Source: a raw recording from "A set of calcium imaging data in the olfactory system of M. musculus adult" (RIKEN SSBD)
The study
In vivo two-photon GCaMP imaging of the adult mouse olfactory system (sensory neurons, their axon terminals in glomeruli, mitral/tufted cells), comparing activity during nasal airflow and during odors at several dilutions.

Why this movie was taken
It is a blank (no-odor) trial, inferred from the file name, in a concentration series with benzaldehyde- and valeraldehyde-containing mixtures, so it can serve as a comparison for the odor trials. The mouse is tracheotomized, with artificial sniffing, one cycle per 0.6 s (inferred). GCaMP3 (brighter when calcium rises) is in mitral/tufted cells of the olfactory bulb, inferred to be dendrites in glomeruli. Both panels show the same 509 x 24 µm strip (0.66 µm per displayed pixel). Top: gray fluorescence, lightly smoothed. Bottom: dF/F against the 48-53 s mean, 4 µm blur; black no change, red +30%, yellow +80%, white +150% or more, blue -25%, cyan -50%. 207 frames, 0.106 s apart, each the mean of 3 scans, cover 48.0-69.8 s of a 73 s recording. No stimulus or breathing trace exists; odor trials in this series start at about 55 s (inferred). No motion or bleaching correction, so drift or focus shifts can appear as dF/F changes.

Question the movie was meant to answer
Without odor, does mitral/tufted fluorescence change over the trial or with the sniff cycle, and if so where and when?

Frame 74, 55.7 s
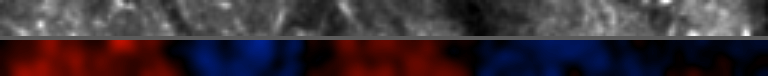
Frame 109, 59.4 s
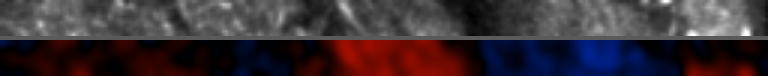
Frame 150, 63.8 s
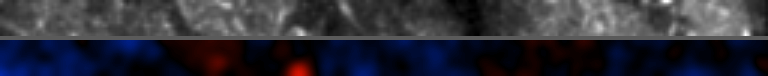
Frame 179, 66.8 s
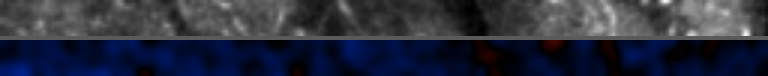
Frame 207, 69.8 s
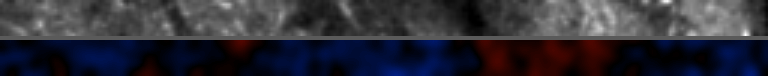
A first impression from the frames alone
One probable cell body brightens as the surrounding dendrites shut down. Seen: a focal signal is present by about 59.7-60.4 s, peaks at about +33% near 62.6 s while nearly all neuropil is below baseline, persists to 66.0 s and is nearly gone by 66.4-66.6 s. It shows little sniff rhythm. Notes report the same spot rising late in odor trials. Inference: an offset or rebound response, delayed calcium accumulation in a soma, or an interneuron or external tufted cell released from inhibition. A focus shift remains possible because the structure becomes sharper in the raw fluorescence and lies at the strip edge.

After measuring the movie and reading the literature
One olfactory-bulb cell brightens slowly and late
In one mouse, a single small cell-like spot beside the olfactory glomeruli brightened slowly over several seconds in all five recordings checked, including a nominal no-odor one, but it began to rise before the stimulus ended, so it is not simply a response to the stimulus switching off.

What could not be tested comes first: stimulus length never varies, there is no structural marker and no cell label, and the source paper was not readable. Cause and cell type are therefore open, and everything below concerns one cell in one mouse, one trial per condition.

Glomerular dendrites in this strip react to the stimulus quickly, ride on the sniff rhythm and stop when it stops. One small rounded body in the dark gap between two glomeruli behaves differently. In the nominal blank it is near baseline when glomeruli switch on around 55.2 s, creeps up, then steps to +0.68 dF/F at 62.9 s, when the glomeruli that had responded are below baseline. By about 67.5 s it is back. The first reader's timing and place are right; the visible body is 6-12 um across, not 15.

In the blank this is not motion: no vertical drift, at most 0.2 pixel sideways, and shifts much larger than that change the region by 1-18%. Depth shift cannot be measured directly, but landmarks stay alike. It is not neuropil light either: the late rise survives subtraction of the gap beside it in 5 of 5 movies. Its sniff rhythm in the blank is at noise, and an added rhythm of 0.06 was recovered; a weak rhythm may exist in three odor trials. Frame averaging does not hide the rhythm, which neuropil shows.

The slow rise repeats in 4 of 4 other movies. These count against an offset response. Before offset the cell exceeds its own baseline range in 5 of 5, it peaks before offset in trial 35, and an offset-only model fits poorly (R2 at most 0.56) where a slow on-driven one gives 0.77-0.96. A faster rise after offset appears in 3 of 5 but not in the other two, and in the blank it barely exceeds drift. Release from inhibition is thus possible but untested.

The 'blank' is not silent: two glomeruli respond from about 55.2 to 61.5 s, so residual odor or airflow switching is likely (inference), and the cell's event should not be called odor-free.

Nearest opened paper: PMC4219419 reports slow rise and decay in some mitral cells and interneurons, but fast tufted cells without off responses. PMC3578271 shows true OFF juxtaglomerular neurons and notes astrocyte responses to long odors. What remains new is one repeatable example of a known kind of slow response, weakly or not tied to the sniffs around it. Varying stimulus duration, with the full field, would decide it.

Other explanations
1. Pure offset or rebound response (first reader's first choice). For: 4 of 5 peaks come 1.3-1.7 s after offset. Against: pre-offset rise in 5 of 5, trial 35 peaks at 60.7 s, offset-only fits are poor. About 0.04.
2. Slow drive plus release from inhibition at offset. For: acceleration in 3 of 5, and in 39 and 44 both neighbours (glomC, glomM) fall sharply; in the blank only glomM and glomL do. Against: 2 of 5 do not accelerate, single trials, the blank's step barely exceeds drift, inhibition was never measured. About 0.25, a sub-case of the best explanation.
3. Astrocyte. For: seconds-long rise and decay, little or no sniff rhythm; PMC3578271 says bulb astrocytes respond to 10 s odors. Against: indicator is said to be in M/T cells, amplitude reaches about 2. Mouse line unknown. About 0.2, not excluded.
4. Glomerular-layer interneuron. Slow rise and decay are reported in this class; expression is doubtful. About 0.15.
5. Focus or sideways movement. Blank: shift tests and landmarks argue against. Sideways drift in trial 35 reaches about 1.6 px but a 1.5 px shift changes the region by 1%. Depth shift cannot be measured; landmark correlation falls to 0.69-0.92 in 35 and 36, where glomerular responses also change the pattern. About 0.04.
6. Neuropil bleed-through. It may explain the small onset step but not the late rise, which survives subtraction in 5 of 5. About 0.02 for the main signal.
7. Chance spontaneous event. 5 of 5 in the same trial window; largest smoothed baseline deviation 0.17 in size. About 0.02.

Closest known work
Nearest: PMC4219419 (opened), two-photon imaging of mitral, tufted and glomerular-interneuron somata. Same: some mitral cells and interneurons rise and decay slowly, some keep increasing during 15 s odors, and most of their maxima come later than 3 s. Differs: tufted cells there were fast, over 70% of responses peaking within 3 s, with no off responses in almost 1000 eTC-odor pairs; stimuli were 1 and 15 s. Left as new here: one example, repeated across five conditions, with a sniff rhythm much weaker than in adjacent neuropil; cell type unknown.
PMC3578271 (opened): juxtaglomerular OFF neurons, 3% of responders, proven by varying duration. Ours starts before offset and duration was not varied. Also describes astrocyte responses.
PMC8059884 (opened): slowly facilitating glutamate signals and prolonged increases that return slowly after odor; glomerular dendrites, not a soma.
PMC6597857 (opened): inhalation-linked tufted and mitral soma signals under artificial inhalation; ours is weakly or not linked.
PMC5719977 (opened) and PMC3610170 (opened): M/T GCaMP imaging; nothing matching in the passages read.
PMC6397951 (not opened, listing only): onset latencies of juxtaglomerular cells sharing a glomerulus are narrowly confined, unlike this slow cell.

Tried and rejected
Against my reading: the blank's post-offset step is barely outside baseline drift; trials 35 and 36 do not accelerate; 10%-rise times vary from 55.3 to 57.4 s, so my first statement of a common start at 57-58 s was wrong; trial 35's time course correlates only 0.30-0.39 with 34, 39 and 44; sniff rhythm is 1.8-2.7 times noise in 36, 39 and 44, and a power-ratio test gave 7.0 in 44 and 7.0 late in 39.
Rejected for the blank: sideways or vertical motion, clipping, duplicated frames. Clipping was 0.7% of cell pixels at peak in trial 39 only.
No second structure with the blank's time course was found (best correlation elsewhere 0.55); in odor trials the best were 0.68-0.95, not shown to be cells. The fine process on the right follows the stimulus in the blank rather than the cell. In the blank the right edge of the region (0.23 at 56-58 s) carries neighbour signal; the centre does not (-0.07).
Projection, averaging and excerpting: each frame averages 3 scans (0.106 s), enough to follow 1.67 Hz, which is seen in neuropil; lower-panel blur is avoided by using the gray panel, itself lightly smoothed. The 24 um strip cuts the body. The 48-69.8 s excerpt hides earlier spontaneous events and the end of decay in trial 44.
The first measurement script ran out of memory after the blank and was rerun.

